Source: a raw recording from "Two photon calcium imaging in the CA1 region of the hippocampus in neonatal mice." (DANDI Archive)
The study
The authors used two-photon calcium imaging of hippocampal CA1 in unanaesthetised, head-fixed mouse pups aged 5 to 12 days, recording spontaneous body movements in most sessions. It covers pyramidal cells and inhibitory interneurons.

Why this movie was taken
It is one of many spontaneous-activity recordings collected to compare neuronal activity with the pup's own movements across ages. This excerpt was not chosen for its content and may be uneventful. Wild-type Swiss pup, postnatal day 12; upper part of the CA1 pyramidal layer. One grey panel shows GCaMP6s (AAV1, synapsin promoter, injected into the ventricle at P0), expressed in both cell types; brightening reports calcium rises. No marker separates the types. No stimulus. Recorded movements: twitches at 7.8 and 17.2 s, complex movements at 25.8-29.7 s, startle at 47.8 s. The clip has 168 frames over 59.36 s, about 0.36 s apart, each averaging 3 raw frames (acquired at about 8.4 Hz), so faster changes are blurred. Nominally 1 µm per displayed pixel, about 366 x 350 µm. Motion-corrected by the authors, edges trimmed, lightly smoothed, fixed contrast; no bleaching correction. Movements can still shift the focal plane and mimic brightness changes.

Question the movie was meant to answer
Which cells change in fluorescence, when, and do these changes bear any relation in time to the recorded movements?

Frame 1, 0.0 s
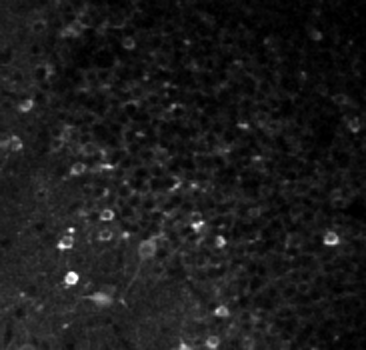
This is CA1 of an awake twelve-day-old pup, where tightly packed pyramidal cells fire sparsely and local GABAergic interneurons restrain them. When a neuron fires, calcium enters through voltage-gated channels and GCaMP6s brightens, then fades over a second or more, so each signal is a slow trace of spiking. In younger pups, twitches feed sensory signals back to the hippocampus and recruit CA1. Work on this age range indicates that near the end of the first postnatal week this gives way to reduced firing after movement, as inhibition onto pyramidal cell bodies grows. The recording can therefore test whether cells here rise, fall or ignore the pup's movements.

At the start the pyramidal cells look mostly quiet: their somata form a mosaic of dim bodies outlined by faintly labelled neuropil. Scattered cells are brighter, many as rings because the sensor stays out of the nucleus. A few with filled nuclei may simply express too much sensor. Toward the sparser tissue, probably the border with stratum oriens, a large round soma extends processes and a spindle-shaped cell lies nearby; both are probably interneurons, judged by shape and position alone. One frame cannot separate resting expression from activity, so brightness here is only a baseline.

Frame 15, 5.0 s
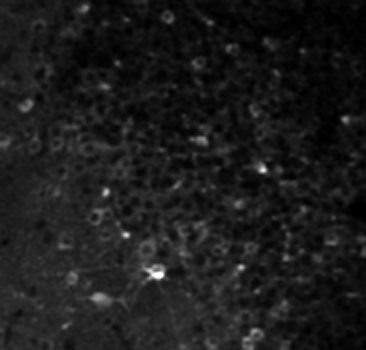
CA1 quietens for about three seconds and then picks up again while the pup makes no recorded movement, so the recovery is internally generated or driven by inputs the movement record does not capture. The brightest round cell in the sparser tissue decays over several seconds, as expected for GCaMP6s after a burst. Much of its initial brightness was therefore activity, rather than the overexpression I suggested for some filled cells. A compact cell in the layer, beyond the large round soma, stays bright to about 1.8 s and has largely faded by 4.3 s, when other somata are rising.

Two different multipolar neurons beside the large round soma, about 20 µm apart, fire in turn: one flares briefly at 1.1-1.4 s, the other brightens abruptly from 4.6 to 5.0 s, calcium rising in its soma and processes together. That suggests a strong burst; the shapes fit interneurons, but pyramidal cells with basal dendrites are possible. Neighbouring somata stay in place and the cells change in different directions, which argues against a focal shift. The spindle-shaped cell and the large round soma both dim until 3-4 s, and the spindle cell is recovering by 5.0 s.

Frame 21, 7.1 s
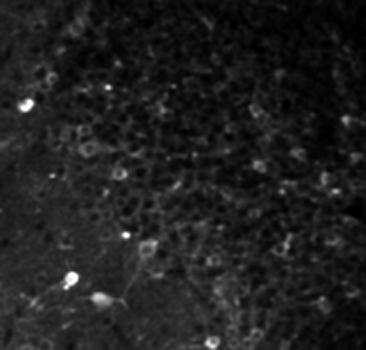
CA1 activity builds collectively here, and all of it precedes the 7.8 s twitch, so that recorded movement cannot have driven it. Among about 390 sampled sites, new calcium rises come at 35-40 per second by 6-7 s, against about 8 per second near 2-3 s, and the dim background of the whole field brightens with them. A common change in drive or network state is therefore likely, although each cell still fires at its own moment. The multipolar cell that burst at 5.0 s clears most of its calcium in about two seconds with no visible second rise, consistent with one brief burst followed by calcium extrusion and GCaMP6s unbinding.

Pyramidal-layer cells with dark nuclei light up at staggered times: one near 5.3 s that is already fading by 6.8 s, others near 6.0 and 6.4 s. Toward the end, two cells in the sparser tissue brighten strongly, one by 6.8 s and a round one at 7.1 s, together with a thin process. The sharp, separate onsets of these cells argue against a focal shift.

The spindle-shaped cell and the large round soma both gain calcium as the activity builds, so these two putative interneurons are probably recruited by the same drive as the pyramidal cells.

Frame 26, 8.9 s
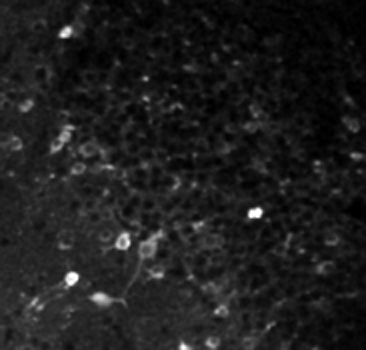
The twitch at 7.8 s falls at the peak of a build-up that started seconds earlier, and it is accompanied by a scattered group of active CA1 neurons, not a population burst. In the frame at the twitch, an elongated cell with a short process lights up beside a neighbour that had begun to rise by 7.5 s, and another cell far away in the sparser tissue brightens, then strengthens by 8.2 s. The spindle cell and the large round soma, both climbing since about 4 s, peak at 8.2-8.5 s, which points to more firing in these two putative interneurons. In the twitch frame itself, order is unresolved.

One change does follow the twitch: the compact cell in the layer beyond the large round soma, dark since about 5 s, nearly doubles in brightness at 8.2 s, in the next frame, while the cells around it hold their places. Sensory feedback could drive it. A ring-shaped soma next to the large one follows at 8.5 s, the multipolar cell that burst at 5.0 s rises again more weakly at 8.5-8.9 s, and a compact bright pair lights up at 8.9 s. Staggered onsets preceded the twitch, so coincidence is possible for any one of them. Most pyramidal somata stay dim. The round cell lit at 7.1 s flares again at 8.9 s, suggesting prolonged firing.

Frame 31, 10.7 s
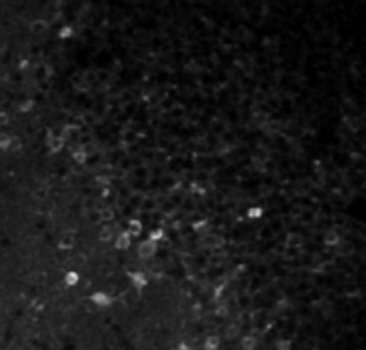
CA1 falls into a lull two to three seconds after the 7.8 s twitch: new calcium rises drop from 30-40 per second around the twitch to about 10 per second at 9-11 s, and the background of the whole field dims. Cells that fired earlier, including the ring-shaped soma lit at 8.5 s, the pyramidal-layer pair and the round cell in the sparser tissue, decay without an obvious second rise. Calcium clearance explains that fading but not the shortage of new onsets, so firing itself has probably dropped. Post-twitch inhibition would fit, and so would the natural end of a wave that began before the twitch.

A few neurons still fire on their own schedule. The multipolar cell that flared near 1.1 s lights up again from 9.2 s and is fading by 10.7 s, so it probably fires in brief, repeated bursts. A compact cell touching the large soma climbs until about 9.6-10.0 s, and a ring-shaped neighbour follows at 10.3-10.7 s. The compact cell beyond the large round soma, lit just after the twitch, rises once more at 9.6 s and then decays.

The large round soma and the spindle cell dim together, and the long process of the former fades from view. Reduced firing is likely, though a slight focal change could add to it.

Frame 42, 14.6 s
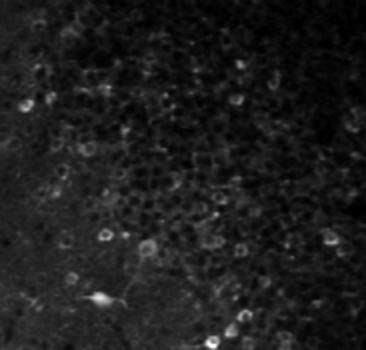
CA1 recovers from the lull, and two putative interneurons become active together while the pup makes no recorded movement, suggesting shared excitatory input or a common change in network state. The spindle-shaped cell and the large round soma are both dim at 12.4 s and rise from 12.8 s; the spindle cell is bright along its processes by 13.9 s, and the long process of the round soma reappears. They rose together in the same way before the first twitch, so this looks like a recurring pattern. A slight focal change could add to it, but the nearby round cell keeps fading, so focus alone is unlikely.

In the pyramidal layer new calcium rises return to 25-30 per second and beyond, spread over many cells. A ring-shaped soma rises sharply by 11.4 s, peaks near 12.1 s and then decays over more than two seconds; a cell beside it follows by 12.8 s. Three neighbours near the layer's edge light up in sequence, the middle one at 13.9 s and the others at 14.2 and 14.6 s. Shared input could explain such staggered local groups, but so could chance. The multipolar cells have faded.

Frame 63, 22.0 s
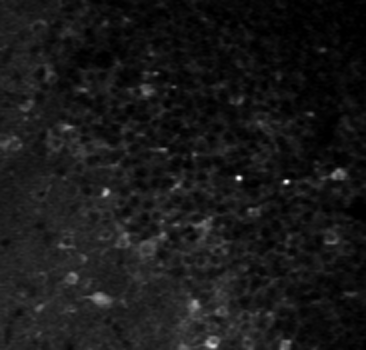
CA1 activity builds before the 17.2 s twitch, so the twitch did not trigger this wave, but a deep lull follows it. New calcium rises are most frequent at 15-16 s, nearly 50 per second, when many ring-shaped somata are lit and the spindle cell and large round soma, the two putative interneurons, have high calcium. Shared drive to local interneurons and pyramidal cells could explain this. Both stay bright through 18.5 s, then dim by 20.6-22.0 s.

Around the twitch, a compact cell in the layer and another at the field's edge are very bright at 17.1 s; that averaged frame cannot settle their order. The cell beyond the large round soma that lit just after the first twitch is still dark at 17.1 s, doubles in brightness at 17.4 s, peaks at 17.8 s and then decays. A rise in the frame after both twitches suggests feedback or a motor-related signal, though two cases prove little. Other cells light up at 18.5-19.5 s.

From 19 to 21.7 s new rises fall to 8-11 per second, half the average or less, and the background dims. Calcium clearance cannot remove new onsets, so firing has probably fallen; inhibition is one explanation, the end of the wave another. Two intense spots at 22.0 s, smaller than somata, may be active dendrites or tips of somata.

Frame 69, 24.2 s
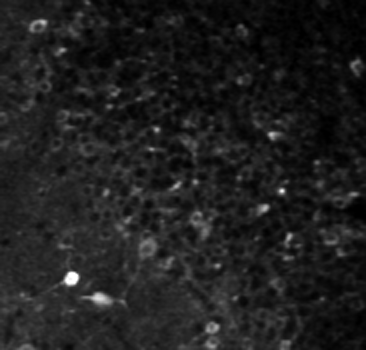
CA1 activity builds again with no movement recorded, before the complex movements due at 25.8 s. Feedback from those movements therefore cannot explain this rise; internal drive, or a state change preceding movement, could.

Pyramidal-layer cells again fire at separate moments. An irregular soma beside the cell that lit after both twitches rises by 22.4 s, peaks near 22.7-23.1 s and decays while a ring-shaped neighbour lights up at 23.5-23.8 s. The multipolar neuron that burst at 5.0 s shows only a modest rise at the same time. A distant ring-shaped cell jumps at 23.1 s and is fading by 24.2 s.

The spindle cell and large round soma brighten again, and the latter's long process reappears by 23.8 s. This is their third joint rise during a build-up, which strengthens the case for shared drive to these putative interneurons, although a slight focal change could help reveal the process. The nearby round cell, dim until 23.5 s, reaches very high calcium within two frames and its process lights up, suggesting a strong burst. The two small intense spots fade within about a second, fitting brief calcium events in dendrites or soma tips.

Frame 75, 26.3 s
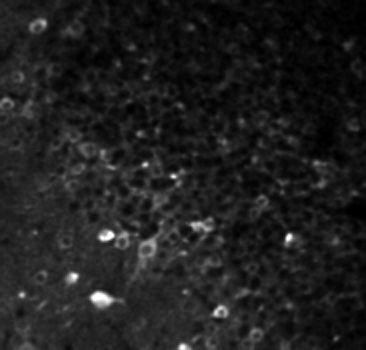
CA1 enters the complex movements with activity already under way, so the first part of this rise cannot be feedback from them. The large round soma gains calcium gradually from 24.5 to 25.6 s, and a thick process toward the pyramidal layer becomes visible along with its long one. The spindle cell stays high. Elsewhere, a ring-shaped cell jumps at 24.5 s and fades within about a second, an irregular cell rises from 25.2 s, and the round cell that burst earlier decays.

As movement starts, one ring-shaped soma at the layer's border reaches very high calcium in the 25.9 s frame. Its neighbours still look much as before, so a strong burst is likely, though its order relative to movement onset is unresolved.

In the 26.3 s frame the cell beyond the large round soma that lit after both twitches brightens again, nearly doubling, for the third movement in a row. This frame is less trustworthy: the spindle soma looks broader but loses one process, and the mosaic of somata changes, suggesting the focal plane moved. Cells newly bright there may be firing or merely brought into focus, and no population-wide burst is evident.

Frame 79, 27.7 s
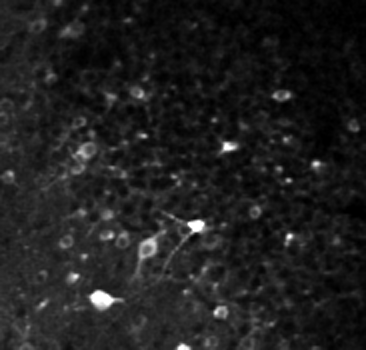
Complex movements coincide with sustained recruitment of a third putative interneuron, the neuron in the pyramidal layer beyond the large round soma. It occupies the same place, within about 2 µm, as the compact cell that lit in the frame after each twitch, so it has now risen with all three movements so far. Its soma gains calcium from 26.3 to 27.7 s, and two long, slightly beaded processes become progressively clearer. The rise is longer and stronger than after the twitches, which suggests continued firing rather than one brief burst. The shape suggests an interneuron but does not prove it. Movement-related input or arousal could drive it.

The spindle cell's lost process returns at 26.7-27.0 s and disappears again by 27.4 s, supporting a shifting focal plane. The new neuron nevertheless brightens through these shifts, so focus alone is unlikely to explain its rise. The large round soma also gains calcium.

Pyramidal-layer cells remain staggered: a border ring soma fades after 27.0 s, an elongated ring appears by 27.4 s, and a compact cell jumps at 27.7 s. Most somata stay dim, so recruitment remains selective.

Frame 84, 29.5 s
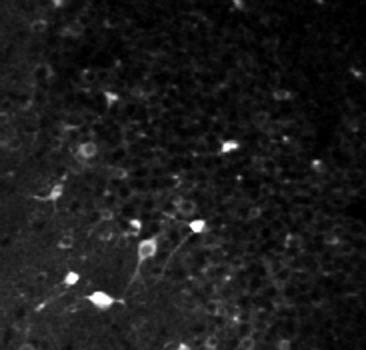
The three putative interneurons stay calcium-rich through almost the whole movement episode, while fewer and fewer other neurons join. New calcium rises fall from 27 per second at 27 s to 14 and then 7 per second by 29 s, although the pup is still moving. The spindle cell and the neuron beyond the large round soma remain very bright and the large round soma stays high, which points to continued firing, though slow calcium clearance and a near-saturated display could hide changes in rate. Inhibition from such cells could be limiting recruitment, but the activity that built before movement may simply be running out.

The round cell near the spindle cell bursts again: calcium climbs from 27.7 to 28.4 s, its process lights up, and it stays near the display limit to 29.5 s. It fired similarly before movement began, so movement is not required. A triangular soma in the layer jumps at 28.1 s and is clearly fading by 29.1 s, while the compact cell lit at 27.7 s stays high.

Several ring-shaped somata fade meanwhile, and no population burst builds. At 29.5 s a multipolar cell toward the sparser tissue sharpens along with its processes, and a cell beside the large round soma brightens. Firing is likely, but refocusing could contribute for the multipolar cell.

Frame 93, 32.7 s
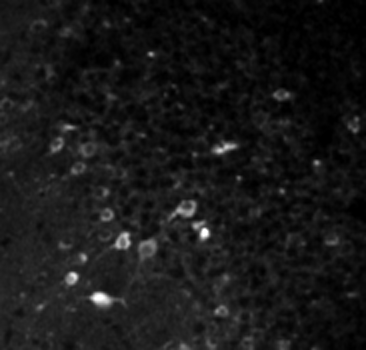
The third putative interneuron loses calcium as the complex movements end at 29.7 s, and CA1 as a whole stays quieter than usual. New calcium rises drop to about 4 per second at 31 s and stay at 12 per second or fewer through 32.7 s, about half the average or less, while the background dims. A third lull therefore follows a movement, pointing to a real fall in firing after movement; inhibition could cause it, but exhaustion of the preceding activity is an alternative. The neuron is still very bright at 29.9 s, clearly weaker with its long process gone by 30.6 s, and at 32.7 s has lost most of its rise. Having risen with every movement so far and fallen after each, it probably receives movement- or arousal-linked drive. The large round soma also declines, and the spindle cell stays bright, so the putative interneurons do not switch off together.

The lull is not a silence. A ring-shaped soma jumps by about 30.2 s then decays, and a pear-shaped cell beside the fading interneuron rises and stays lit. A compact neighbour and a cell beside the large round soma light up strongly by 32.7 s. Such selective, opposite changes make focus alone unlikely. Falling interneuron activity could favour these late cells, but their timing may be chance.

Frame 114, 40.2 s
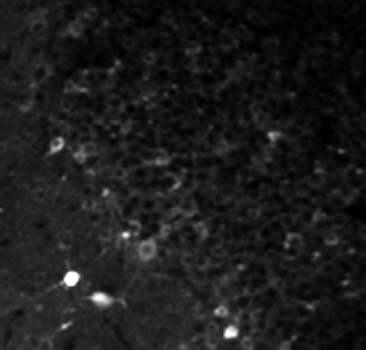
CA1 recovers from the post-movement lull and keeps firing through more than seven seconds without a recorded movement, so this sparse activity needs no movement to sustain it. New calcium rises return to roughly 15-30 per second. The round cell near the spindle cell fades until about 35.5 s, is intensely bright by 36.3 s, clears much of its calcium by 39.1 s and bursts again by 39.8-40.2 s, its process lighting up. It has now burst both during movement and at rest, favouring intrinsic bursting or recurrent internal input over movement feedback.

Adjacent ring-shaped somata light up together at 34.1 s and fade by 36.3 s, perhaps through shared input. The multipolar neuron that burst at 5.0 s bursts again at 35.5-36.3 s and is weak by 37.7 s. The pear-shaped cell stays lit far longer, fading only after about 36.3 s, so it probably fired repeatedly.

The spindle cell remains calcium-rich, the large round soma moderately so. The third putative interneuron is near its resting level except for a small, brief rise at 37.7-38.0 s, with its surroundings unmoved. Its firing is therefore not confined to recorded movements, but this event is weaker and shorter than those around the stronger movements.

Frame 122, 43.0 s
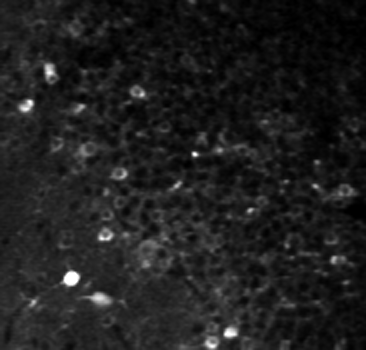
CA1 keeps up its staggered firing during rest, almost five seconds before the startle at 47.8 s, with several strongly lit cells but no steady growth in the number of cells joining. Internal drive is therefore the likeliest source. A pear-shaped soma at the layer's edge is bright from 40.5 to 41.2 s and then decays. A ring-shaped soma beside stratum oriens jumps by 41.2 s and peaks near 41.6 s, and two neighbours deeper in the layer flare at 41.2 s and fade by 42.7 s. Two of the three neighbours near the layer's edge that fired together near 14 s are again both very bright by 41.6 s, which favours shared input over chance. Another ring follows at 41.9 s, then by 42.7-43.0 s a distant group of three near the layer's edge.

The round cell's process brightens sharply at 41.6 s and fades by 42.7 s, suggesting another burst that its near-saturated soma hides. The spindle cell dims slightly. The large round soma blurs and its long process disappears by 43.0 s, so either its firing has dropped or the focal plane has moved. The third putative interneuron stays at its resting level.

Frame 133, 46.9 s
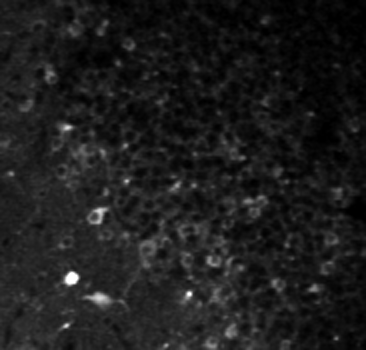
CA1 keeps up its sparse turn-taking until about a second before the startle at 47.8 s, with no build-up into a population burst. The cells active at 43.0 s clear their calcium at different rates: the group near the layer's edge has mostly faded by 44.4 s, while a bright cell toward stratum oriens declines gradually until 46.9 s, suggesting a larger calcium load or some continued firing.

Other neurons take over. A wedge-shaped soma appears by 44.4 s, peaks near 44.8 s and has largely faded by 46.9 s. A ring-shaped cell deeper in the layer follows by 45.5 s. At the oriens border, a soma is strongly lit by 46.2 s together with a thick process entering the layer, probably a pyramidal cell bursting with calcium entering its proximal dendrite.

The large round soma sharpens and its long process returns by 46.2 s. Refocusing probably contributes, so its earlier blurring is weak evidence for reduced firing. The spindle cell stays calcium-rich, and the third putative interneuron remains without clear recovery.

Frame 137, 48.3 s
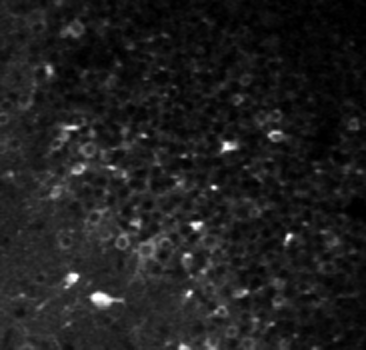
The startle at 47.8 s is followed by scattered recruitment of CA1 neurons, with more new calcium rises in the next second than in the one before, but still well short of a population burst. Two cells near the oriens border are already bright by 47.3 s, so the startle did not cause their rise.

The third putative interneuron is dark at 47.6 s and more than doubles in brightness at 48.0 s as a triangular soma at its usual place, so it has now lit with all four recorded movements, each time within about half a second. In that frame the focal plane has probably moved: the spindle soma looks rounder and brighter but loses a process, the round cell changes shape, and the large round soma's long process gives way to shorter branches. Refocusing could exaggerate the 48.0 s rise, but the cell brightens further at 48.3 s while these landmarks hold their shapes.

Between those frames an irregular soma deep in the layer becomes intensely bright; it also fired during the complex movements but not clearly with either twitch. A ring-shaped soma beside the large round one and several others brighten. Calcium entry is likelier here, consistent with startle-related sensory or arousal input, though chance remains possible. The earlier pyramidal cell burst at the oriens border had been fading since 47.3 s.

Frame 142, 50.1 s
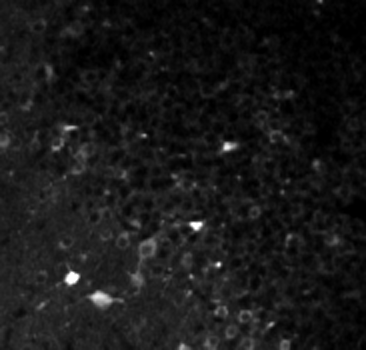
CA1 falls sharply quiet after the startle: the cells recruited around 48.0-48.3 s clear their calcium over about two seconds, and by 50 s very few new ones replace them, only 3 to 4 new calcium rises per second against an average near 22. Fading of the lit cells is ordinary GCaMP6s decay, but the near-absence of new onsets points to a real drop in firing. Post-startle inhibition would explain it, though it is not measured here.

The third putative interneuron does the opposite. It gains calcium through 49.4 s and stays very bright at 50.1 s, with thin, beaded processes emerging, which points to continued firing rather than refocusing alone. An interneuron firing while most of its neighbours fall silent is what local inhibition would look like, but one cell cannot account for the whole field and its targets are unknown.

The round cell near the spindle cell stays near the display limit, while the spindle cell dims slowly. The large round soma's long process returns by 49.1 s, probably largely through refocusing. A few cells still light up, such as a ring-shaped soma near the oriens border by 49.4 s. The multipolar cell that flared near 1.1 s and 9.2 s shows modest brightness beside that process.

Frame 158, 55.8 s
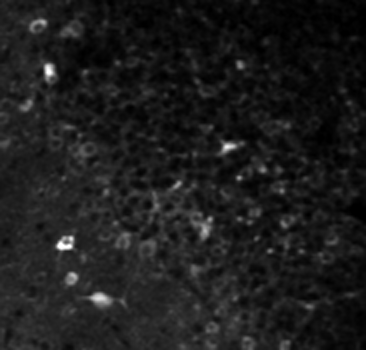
CA1 climbs out of the post-startle lull while the third putative interneuron switches off. New calcium rises are still only 3-4 per second until about 52 s, then recover to roughly 15-25 per second. The interneuron stays very bright until 51.2 s, then loses most of its calcium by 54.0 s apart from a small rise near 53.0 s. The order fits release from inhibition, but a slow network state could produce both changes. The brighter irregular structure beside it at 55.8 s is the neighbouring irregular cell that fired at 22.4 s and 25.6 s.

Other neurons follow separate schedules. The round cell stays near the display limit with its processes visible to about 51.9 s, then clears enough calcium to show a dark nucleus by 55.8 s. The spindle cell dims until about 53.3 s and partly recovers from 54.0 s. The irregular soma deep in the layer that fired after the startle fades until 54.4 s, then lights up abruptly at 54.7 s. With no movement near, this burst shows that movement is not needed to activate it.

Two joined bright somata flare deep in the layer by 53.0 s and then decay, while a ring-shaped soma in the sparser tissue jumps by 55.8 s. With no movement recorded here, internal drive is likely.

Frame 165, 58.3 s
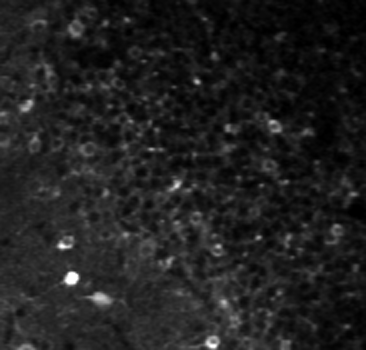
CA1 ends this stretch as it began, with neurons firing in turn and no movement recorded for about ten seconds, so internal drive remains the likeliest source. The round cell near the spindle cell is dim through 56.9 s, then by 57.6 s is very bright with its process lit, its nearby landmarks unmoved. It has now burst repeatedly, mostly outside movement, which fits intrinsic bursting or recurrent input. Its ring-shaped neighbour meanwhile clears calcium slowly, as does the multipolar cell that fired at 54.7 s.

In the pyramidal layer, ring-shaped somata light up by 56.9, 57.6 and 57.9 s. A small spot peaks at 56.9 s and is largely gone by 57.6 s, probably a dendrite or soma tip. The irregular structure beside the possible third interneuron's position fades smoothly, fitting a calcium transient more than refocusing.

The spindle cell stays calcium-rich. The large round soma fades and its process disappears by 57.6 s; reduced firing or a slight focal shift could explain this.

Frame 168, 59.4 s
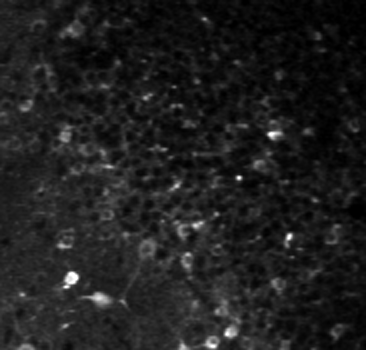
CA1 ends the clip with several cells brightening and still no recorded movement, but a focal shift probably accounts for part of this. From 58.3 to 59.0 s, several ring-shaped somata fade as structures right beside them appear, the round cell changes outline, and the large round soma sharpens until its long process is back by 59.4 s. The putative interneuron's fading near 57.6 s therefore now looks more like defocus than reduced firing.

Firing is likelier where change outpaces these shifts. A ring-shaped soma beside the large round one lights up at 58.6 s and stays lit. Between 59.0 and 59.4 s most somata keep their shapes, yet a cell near the oriens border and a small spot in the layer, perhaps a dendrite or soma tip, brighten abruptly. The place of the third putative interneuron also brightens from 59.0 s, without a recorded movement.

Across the minute, CA1 fired sparsely with or without movement, but not independently of it: new activity fell to its lowest levels two to three seconds after each movement, and the third putative interneuron lit within about half a second of all four.

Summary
CA1 pyramidal cells fire sparsely under local inhibition, and each burst lets in calcium that GCaMP6s reports for a second or more. Small, changing sets of cells lit up throughout, with no population-wide burst, but overall activity rose and fell in slow waves. It built before both twitches and the complex movements, so feedback from them cannot have started those waves; internal drive, or a state change preceding movement, probably did. After every movement it fell. Among about 390 sampled sites, new calcium rises averaged 22 per second, but only 12, 10, 9 and 6 per second from 1.5 to 3.5 s after the first twitch, second twitch, complex movements and startle.

A spindle-shaped cell and a large round soma, putative interneurons by shape, rose together during the build-ups (3.9-8.2, 12.8-14.2 and 22-25.6 s). A third, in the pyramidal layer, lit within about half a second of all four movements (8.2, 17.4, 26.3 and 48.0 s), briefly after twitches and for seconds with the stronger movements.

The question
The movie answers this largely. Most individual cells fire at staggered times without a tight link to movement. Two relations stand out. The third putative interneuron brightened in the frame after each twitch, with little sign of refocusing, and again at complex-movement and startle onset, where focal shifts near 26.3 and 48.0 s may exaggerate the first frame. It was also bright at 0-2 s, rose briefly at 37.7 s and brightened at 59.0-59.4 s with no recorded movement, so the link is strong but not exclusive. Second, a lull followed each movement; shifting the movement times around the clip reproduced so low a rate in about 1% of cases. The only comparable quiet period was 0-3 s, where an earlier movement outside the clip cannot be excluded. The lull supports reduced firing after movement, but does not show that inhibition causes it: the waves might end by themselves. Averaging over 0.36 s and having only four movements limit the conclusion.

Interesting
1. The third putative interneuron lit with all four movements and stayed bright as the field fell quiet after the startle (49-51 s). It may relay movement or arousal signals into local inhibition. Confidence in the timing is high, in its identity moderate, in a causal role low. Interneuron labelling, a calcium-insensitive reference fluorophore and silencing such cells would test it.

2. Post-movement lulls recurred in two recordings from other pups of this age in the same data set. In an eight-day-old pup's recording a clear surge of firing came with movement, about 52 new rises per second against a mean of 22, before the quiet; here it reached only 32-40. That fits weaker movement-driven excitation with age, but quiet after movement occurs at both ages, so it cannot by itself be credited to maturing inhibition. Confidence is moderate for the lull, low for the age difference. Many more movements per pup, with GABA release blocked locally, would test it.

3. The round cell near the spindle cell burst repeatedly (about 7.1, 24.2, 28.4, 36.3, 39.8 and 57.6 s), often lighting its process. Confidence in repeated calcium rises is high; that they reflect intrinsic bursting is a guess. Targeted electrophysiology with synaptic blockers, plus a check for sensor overexpression, would separate intrinsic from synaptic drive.

4. Two neighbours near the layer's edge were active together at 13.9-14.2 s, again by 41.6 s, and at 58.3-59.4 s. They may share input, though chance is possible. Confidence is low to moderate. Shuffled-event statistics over long recordings, then paired recordings, would test it.

